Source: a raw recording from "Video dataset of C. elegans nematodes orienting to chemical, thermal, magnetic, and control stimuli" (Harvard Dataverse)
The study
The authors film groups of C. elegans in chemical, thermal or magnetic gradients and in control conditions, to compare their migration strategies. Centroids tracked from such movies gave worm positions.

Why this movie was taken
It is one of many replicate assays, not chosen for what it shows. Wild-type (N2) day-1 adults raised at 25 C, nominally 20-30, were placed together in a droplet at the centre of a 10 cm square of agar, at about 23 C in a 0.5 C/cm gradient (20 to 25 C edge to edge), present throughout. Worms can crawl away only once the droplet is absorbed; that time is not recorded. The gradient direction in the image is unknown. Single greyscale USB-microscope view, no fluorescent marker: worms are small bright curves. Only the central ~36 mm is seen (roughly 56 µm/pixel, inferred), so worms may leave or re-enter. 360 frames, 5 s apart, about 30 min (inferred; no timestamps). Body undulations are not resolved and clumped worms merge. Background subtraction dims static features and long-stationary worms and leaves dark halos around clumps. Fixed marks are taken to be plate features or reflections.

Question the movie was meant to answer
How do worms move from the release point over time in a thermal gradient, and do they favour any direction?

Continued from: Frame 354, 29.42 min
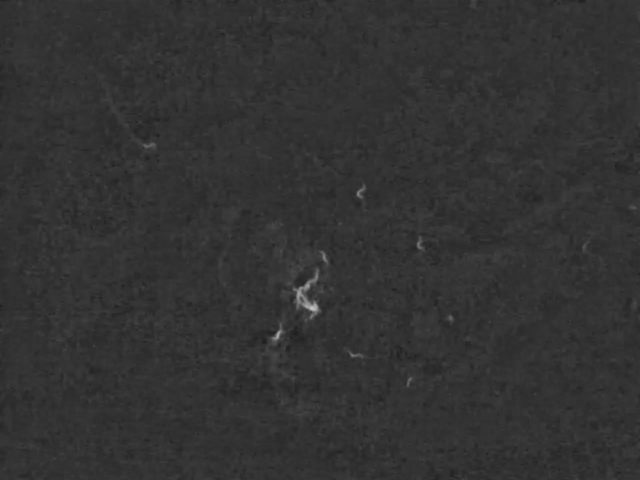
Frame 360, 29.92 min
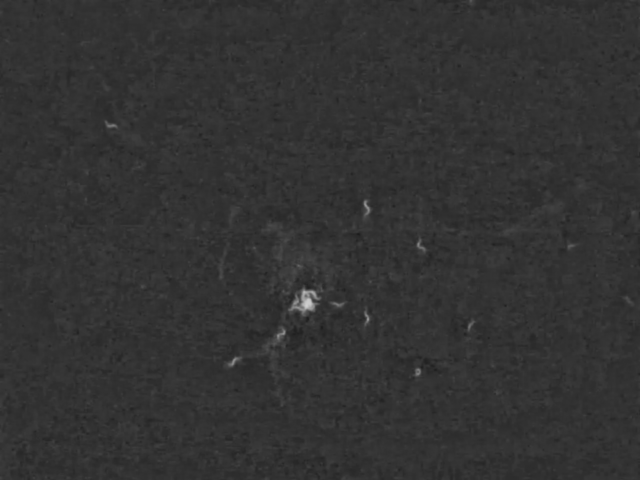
The free worms are mostly turning around, while the clump pulls itself together again. The worm that had stretched from the rim folds back within 10 s, so loosening was again reversible; a capillary pull or the worm's own reversal could do this. The worm released from the arch curls, straightens and crawls back to the rim, then apparently skirts it and lies free beside it, so contact does not guarantee recapture.

The worms lying together beside the clump part at 29.58 min. One crawls off at about 0.15 mm/s, leaving a track, then pauses; the other coils and reopens. Their contact outside the clump thus lasted only about 25 s.

The worm freed below and one outer worm also bend sharply and double back, while the worm on the emptier side bends and heads outward again. These independent reversals fit local search. In other work, worms placed off food often change from frequent reorientation to sparser turning, but only about half show a clear switch (PMC12310198), and time since feeding is unknown here. The filming ends without clear thermal guidance.

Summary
Worms crawl by alternating dorsal and ventral muscle contractions; in other work, AFD thermosensory neurons adjust runs and turns against a memory of cultivation temperature. Here, interactions at the release point dominated. At 0.00 min eight loose worms lay on several sides of a clump. Most rejoined it, one crawled out of view, and none was free by about 5.4 min. Around 9 min curled bodies formed a writhing tangle, probably confined by water, though no film was resolved. One worm nearly escaped at 9.58 min; the first got away at 10.92 min. Release quickened after about 16 min, and about 12-14 objects were loose at 21.75-22.42 min. Release stayed reversible: bodies stretched outward, came off singly or in joined strands, and often returned. Freed worms crawled at ordinary speeds, about 0.1-0.25 mm/s, mixing runs, sharp turns, brief contacts and rests of up to five minutes, as expected of local search. At 29.92 min roughly 11 worms were loose and the clump persisted.

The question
Partly. The movie shows how worms move: gathering first (0.00-5.4 min), then slow, reversible release with looping search around the release point. It does not clearly show a thermal preference. Most freed worms occupied one side (21.75, 24.42 and 29.92 min), against several sides at 0.00 min. That skew could reflect warm-seeking, but also exit position, shared odours or unequal loss from view, and single worms can keep a heading for tens of minutes without any stimulus (PMC3818405). Among three other thermal replicates, one was as one-sided, one moderately so and one hardly at all; a no-stimulus control was more evenly spread. This leaves room for a bias, but the plates were randomly rotated and worms are few and not independent. Opposed long runs by 26.09 min, exits on both sides and independent reversals at 29.92 min argue against a strong shared heading. The warm end of each plate is needed.

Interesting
1. Loose worms regathered, and none was free for over five minutes. Residual moisture, food or pheromone could explain this. Clumps that persisted and then shed worms also appear in the thermal replicates and the no-stimulus controls, so a persistent clump does not need the gradient. The gathering here is certain, its cause is not. Test droplets with and without worms or conditioned buffer, comparing N2 with *daf-22* (defective in ascaroside pheromones), and image the liquid directly.

2. Escape was repeatedly reversed: joined strands formed, broke or folded back (21.75, 24.42 min), although some worms passed or touched the clump and left. Capillary attraction or entanglement could resist the pull. Reversibility is well supported, the force is a guess. Vary humidity and drying time, and measure escape and recapture rates at higher resolution.

3. Crawling worms left tracks, and a resting worm left a mark where it lay. One curved track, laid at about 22.0-22.4 min, kept its contrast to the end of filming, so these marks last at least seven minutes. Grooves or carried liquid could guide later worms. Persistence is certain, guidance is untested. Score track crossing and following against randomised paths, and replace or smooth the agar.

